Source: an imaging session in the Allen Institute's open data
# A quiet cell earns the water with its resting glow while a few neighbours brighten before licking

One cell in the motor cortex of a thirsty mouse was given control of a water spout. The spout arrived in time on all 254 trials, although the signal needed to move it was raised 17-fold along the way. That looks like a neuron learning to fire on demand. Yet the cell was among the quietest of the 30 recorded, and its resting glow was enough to move the spout. It kept meeting the deadline because the whole field of view grew brighter.

The mouse was therefore, in effect, waiting for a spout that came by itself. During that wait five other cells, none of which controlled the spout, built up a small signal that peaked as she began to lick and then collapsed. The clearest task signal in these cells followed the approach of the spout and the start of licking.

## The circuit and the experiment

Layer 2/3 of motor cortex is a recurrent network that combines sensory and thalamic input and passes the result to the deeper output layers. A brain-computer interface tests how flexible this network is by making reward depend on one chosen neuron, the conditioned cell. In earlier work with this task, which chose cells that were already unusually active, mice raised that cell's activity within minutes, about 2.2-fold by the fortieth trial. Brief bursts drove the spout, mostly in the last second before reward, and most neighbouring cells changed little (Daie and colleagues, 2026, preprint).

Here 30 hand-picked cells, 120 µm deep in primary motor cortex and so probably near the top of layer 2/3, were imaged 58 times a second for three minutes of rest and 50 minutes of the task. The mouse was a head-fixed female of nearly seven months. She carried a Cre-dependent Cas9 gene, but the records name no gene target, fluorescent indicator or cell type, and do not say how much training she had. I treat the fluorescence, which includes background light from the surrounding tissue, as a calcium signal from neurons. That is an assumption.

Each trial began with a tone and the spout 7 mm from its final position. Whenever the conditioned cell's fluorescence exceeded a fixed floor, set near its resting level, the spout advanced at a speed proportional to the excess. If it arrived within 10 s, a lick released water. The mouse collected 253 of the 254 rewards. The next trial could start only after the cell's signal had stayed low for 0.2 s, so pauses varied, from 3 to 24 s. The gain, meaning spout speed per unit of fluorescence, was lowered seven times. Trial averages below cover the 241 trials after the first reduction, because the earliest trials lasted only a second or two.

## The conditioned cell won with its resting glow

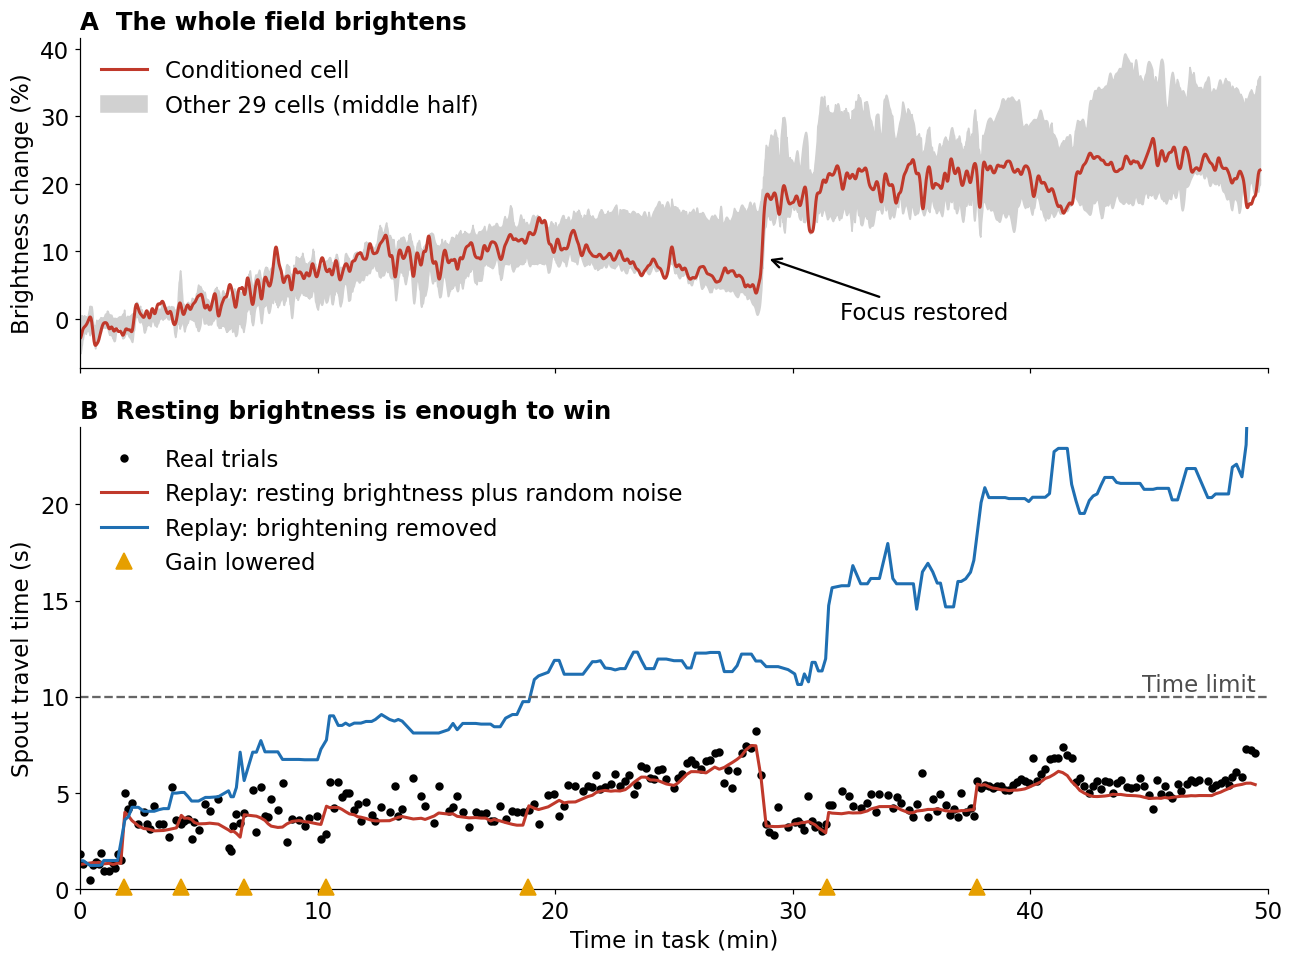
The conditioned cell produced no detectable calcium transient in 50 minutes. About 95% of its moment-to-moment variance was fast measurement noise, enough to hide brief events smaller than about 10%. While the spout travelled, its fluorescence differed from its own running average by −0.1%, give or take 0.2%.

It did not need to do more. The cell began the task 3% above the floor and was above it in 59% of images. At the final gain setting it was above it in 99%. The interface adds up any excess, so a steady offset moves the spout just as firing would.

Replaying the task with an artificial cell shows that this was sufficient (panel B). A signal made only of the real cell's brightness between trials plus random noise wins all 254 trials. It predicts the real travel times with a correlation of 0.86 and a median error of 0.4 s. The timing of the cell's real fluctuations gave no advantage: replayed in their true order they deliver the spout in 4.54 s on average, and shifted to unrelated moments in 4.47 s.

One result points towards learning. The cell's fluorescence during trials, relative to its running average, rose by 0.7% between the first and last thirds of the session. That trend vanished once the signal it shared with other quiet cells, largely tissue movement, was removed. The probable reason for the lack of learning is simple: with no failed trials and no visible bursts, the circuit had almost nothing to reinforce.

## The whole field brightened, and focus set the pace

Between the first and last five minutes the conditioned cell brightened by 23%. So did the median neighbour. All 30 cells brightened, by 5% to 63%, and 18 of them gained more than the conditioned cell did (panel A above). With this slow rise removed, the replayed cell wins only 94 of 254 trials, and none of the last 66. Even with the rise, the spout's median travel time lengthened from 1.3 s at the first gain setting to 5.5 s at the last.

An accident of the session shows how strongly optics governed performance. The tissue gradually slipped about 10 µm out of the original focal plane, the conditioned cell dimmed, and the spout slowed. In the 29th minute the plane came back within about ten seconds, presumably because the experimenter refocused. The cell brightened by 13%, and median travel time fell from 7.1 s to 3.4 s with no change in gain.

Focus does not explain the long rise, since cells back at their original depth were still about 20% brighter than at the start. Noise grew in the way expected from more photons, which argues against a change in detector gain. More light reaching the tissue, a light-induced change in the indicator and a widespread rise in resting calcium all remain possible. None would be learning specific to the conditioned cell.

## Seven cells were continuously active and the rest barely flickered

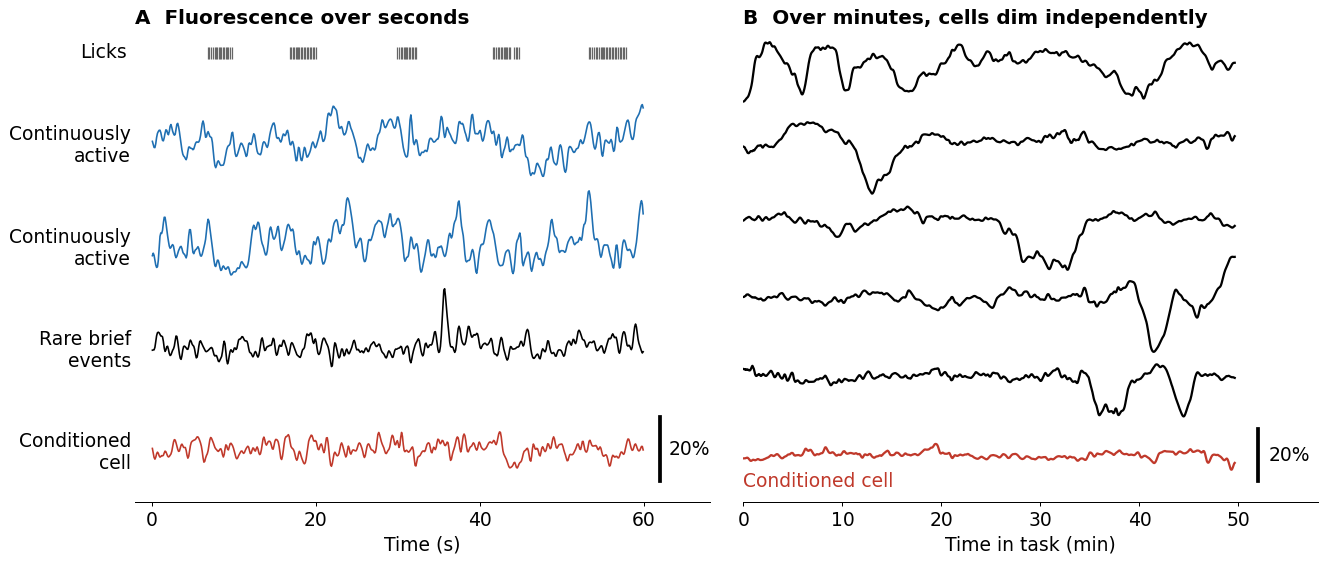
The field was alive, but its signals were small. Seven of the 30 cells showed clear fluctuations of their own, which the other cells could not predict. They wandered up and down continuously on a timescale of about one second, with standard deviations of 2% to 5% of resting brightness (panel A, blue). They lacked the usual pattern of large, isolated transients on a flat baseline.

This activity was a lasting property of each cell. Its strength across cells was nearly identical in the two halves of the task (correlation 0.98). Six of the seven were also the six most active cells during the rest period beforehand. The boundary at seven is a convenient cut through a continuum, and the conditioned cell lay near the bottom of it.

Brief events also occurred, but rarely. The whole field produced 107 sharp rises, spread over 25 cells, against only five equally sharp falls. They were typically 11% in size and about 0.4 s wide, and the other cells did not rise with them. Noise would go both ways equally, so these may be bursts of spikes, although on average they lacked the slow tail of a typical calcium transient. The busiest cell had 16, and the conditioned cell had none.

A signal that moves both up and down suggests a neuron that fires steadily and varies its rate, as many inhibitory interneurons do. An indicator with a bright resting state and little working range could equally make ordinary pyramidal cells look this way. Both explanations are guesses, and a cell that looks quiet here may still have been spiking.

## Licking moved the cortex and made every cell appear to respond

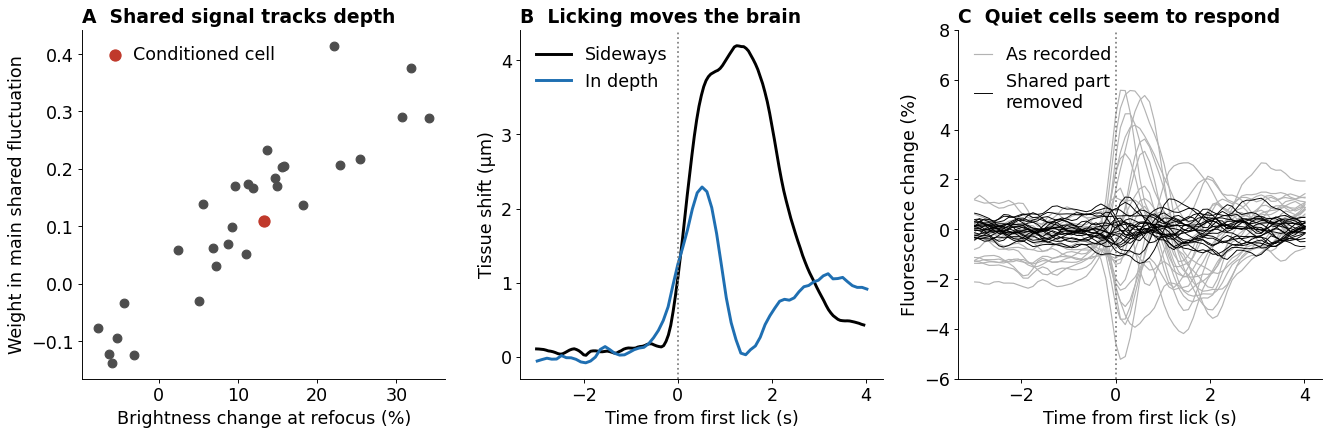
Taken at face value, all 30 cells responded around licking, with average swings of 3% to 19%. Some rose and some fell, as if the cortex held opposing groups of neurons. Much of this was mechanical.

The refocus revealed how each cell's brightness depends on depth: some cells gained up to 34%, while others lost up to 8%. That same pattern across cells matched the largest shared fluctuation in the rest of the session, with a correlation of 0.91 (panel A). This fluctuation carried 34% of the variance in the smoothed signals, and the same pattern led during the rest period. The second largest, with 17%, followed sideways jumps of the image. About half of the population's apparent activity thus bore the signature of movement.

During each bout of licking the tissue slid about 4 µm sideways. Judging from the quiet cells' brightness, it also moved about 2 µm in depth (panel B). The probable cause is force from the jaw and tongue reaching the brain. Depth movement is a known source of false signals in behaving mice (Ryan and colleagues, 2020), because it carries some cells into focus and others out.

In 22 quiet cells, removing what they shared shrank the median lick response from 5.2% to 1.4% (panel C). The responses that follow are what remained after the same removal, which would also discard any real signal common to the whole field.

## Five cells climbed towards the first lick and then fell

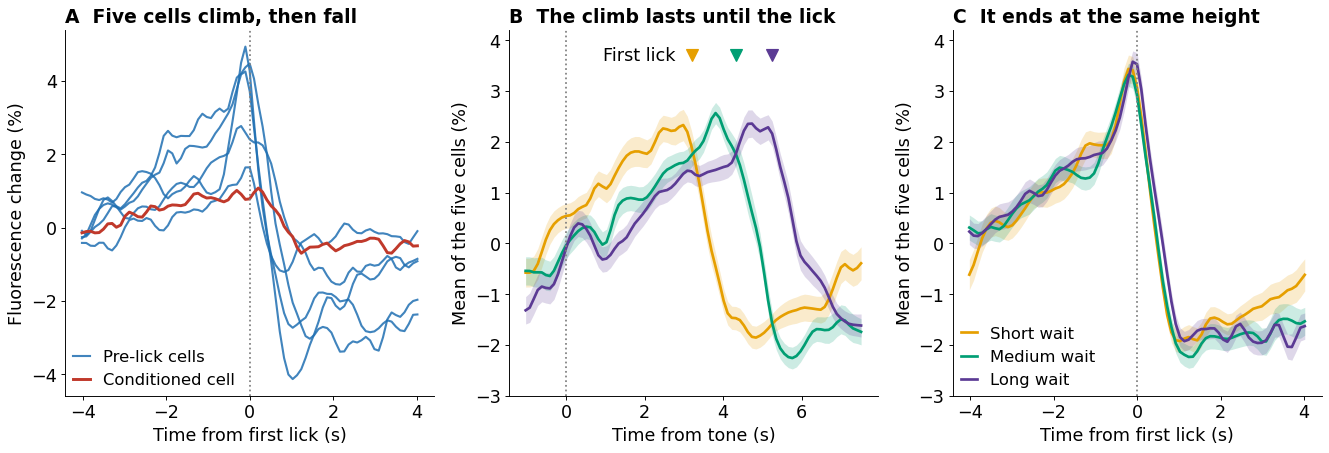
The mouse followed the spout closely. Her tongue first touched it anywhere from 1.9 to 7.5 s after the tone, but nearly always at the same place, with the spout 0.9 mm from the end of its travel (standard deviation 0.3 mm). When the refocus doubled the spout's speed, her wait fell from 5.8 to 2.8 s, and the place hardly changed. The reach of her tongue partly fixes that place. However, the tissue stayed still until about half a second before contact, which suggests she was not licking at the air while she waited.

Five cells, four of them among the continuously active seven, brightened during this wait (panel A). Together they climbed by 1.5% between the first second after the tone and a window 1.2 to 0.5 s before the lick. One of the five did most of its rising only in the last half second, and another active cell, outside the five, dimmed by 1.3% as they climbed. All five peaked within about 0.2 s before contact, when the tissue was already moving, so the peak may belong to the start of the lick itself. They then fell by an average of 4.9%, ranging from 6.6% down to 1.7%, which is little more than the leftover swing of a quiet cell. The group fell on 96% of trials, and its average fall was nearly five times the largest found at randomly shifted times.

In short, medium and long trials, with first licks at 3.2, 4.3 and 5.3 s, the climb continued until the lick (panel B). Just before contact it stood at nearly the same level in each: 3.1%, 3.2% and 2.9% (panel C). The peak stayed 0.1 s ahead of the first lick whether water followed quickly or slowly. The fall was half complete 0.4 s after that lick, before the water, which typically came at 0.64 s. Tasting the reward therefore cannot have started it.

Tissue movement is an unlikely source of the slow climb. It was almost the same size without any correction, 1.4%, and the slight depth change over that interval could supply only about a quarter of it. Nor was it merely recovery from the previous drink, since it still measured 1.2% on the 49 trials that began at least six seconds after the last lick. The sharp peak and the fall are less secure in size, because they overlap with tissue movement. Stricter or looser corrections put the fall between 3.7% and 5.7%.

The climb resembles preparatory activity. In mice that time a lick, frontal cortical neurons ramp up beforehand, and their activity stretches or shrinks with the wait (Yang and colleagues, 2025). These cells may receive a similar rising drive. Here, however, the spout set the wait, and the signal followed the spout's position as closely as it followed the time left until the lick. Its level midway through a trial also did not predict whether the mouse would lick at a slightly nearer or farther spout (correlations within 0.02 of zero). The cells could equally report the approaching spout, expectation of water, or a change in posture.

## Three cells dimmed during licking and fluctuated together

In the three cells with the largest falls, licking did more than end a climb. Together they sank 3% to 4% below their level between trials and stayed low until about two seconds after the last lick, outlasting the sideways shift of the tissue. They may be inhibited, or lose a steady input, while the mouse drinks.

This trio also fluctuated together from moment to moment. With their average task responses removed, their pairwise correlations were 0.23 to 0.31. They shared very little fast noise, so they were not overlapping measurements of one cell. During the earlier rest period one pair was already strongly correlated (0.47), while the other two were near the chance limit of about 0.1. For that pair at least, the coupling existed before the day's first trial, probably through common input or local connections.

Similar timing did not guarantee membership. Of the other two pre-lick cells, one was weakly coupled to the trio (0.16) and one not at all (−0.02). Meanwhile the cell that dimmed during the wait was coupled at 0.20.

The cells kept their preferences. The same five had the largest falls on odd and on even trials. Each kept its time course from before to after the refocus, with correlations of 0.80 to 0.96. The five cells' fall showed no steady growth, measuring 4.3%, 5.9% and 4.4% in successive thirds of the session.

The conditioned cell stood outside the group, correlating with the trio at 0.03 during the task and at zero during rest. It did carry a faint copy of their pattern, with a climb of 0.5% and a fall of 1.4%, so it may not have been wholly inactive. Leftover movement or light from surrounding axons and dendrites could also produce a copy this weak, and it did not strengthen with practice. Daie and colleagues concluded that learning reroutes preparatory activity towards the neurons that control the conditioned cell. That activity came before the trial began, unlike the climb seen here, and this session cannot test the idea.

## Single cells dimmed for minutes at a time

Some of the largest changes private to single cells were very slow (panel B of the second figure, with the field-wide brightening removed). Twelve cells went through a total of 20 episodes in which they dimmed by at least 8% and then recovered. A typical episode was 11% to 12% deep and lasted three minutes. The deepest reached 21%, and durations ran from about one to six minutes. Upward excursions were fewer, and none exceeded about 9%.

Each cell dimmed on its own schedule, with an average correlation between cells near zero. Laser power, focus and general arousal would all have affected many cells together. Long pauses in steady firing could lower calcium in one cell, but eight of the twelve showed little second-to-second activity to begin with. Slow changes in resting calcium, or small local shadows drifting over the tissue, are other guesses. The conditioned cell happened to escape these episodes. A typical one would have removed more than half of its margin above the floor, even late in the session.

## What this session shows

In this one mouse, a few stable, partly coupled cells in upper motor cortex brightened as the spout approached and dimmed once licking began, while the cell that controlled the reward contributed almost nothing but its brightness. The session says nothing against the learning seen in other animals, and nothing about any effect of gene editing, because success here never required the cell to change its activity. It does suggest that pre-lick activity in this circuit persists when the moment-to-moment activity of the chosen neuron has almost no bearing on the outcome.

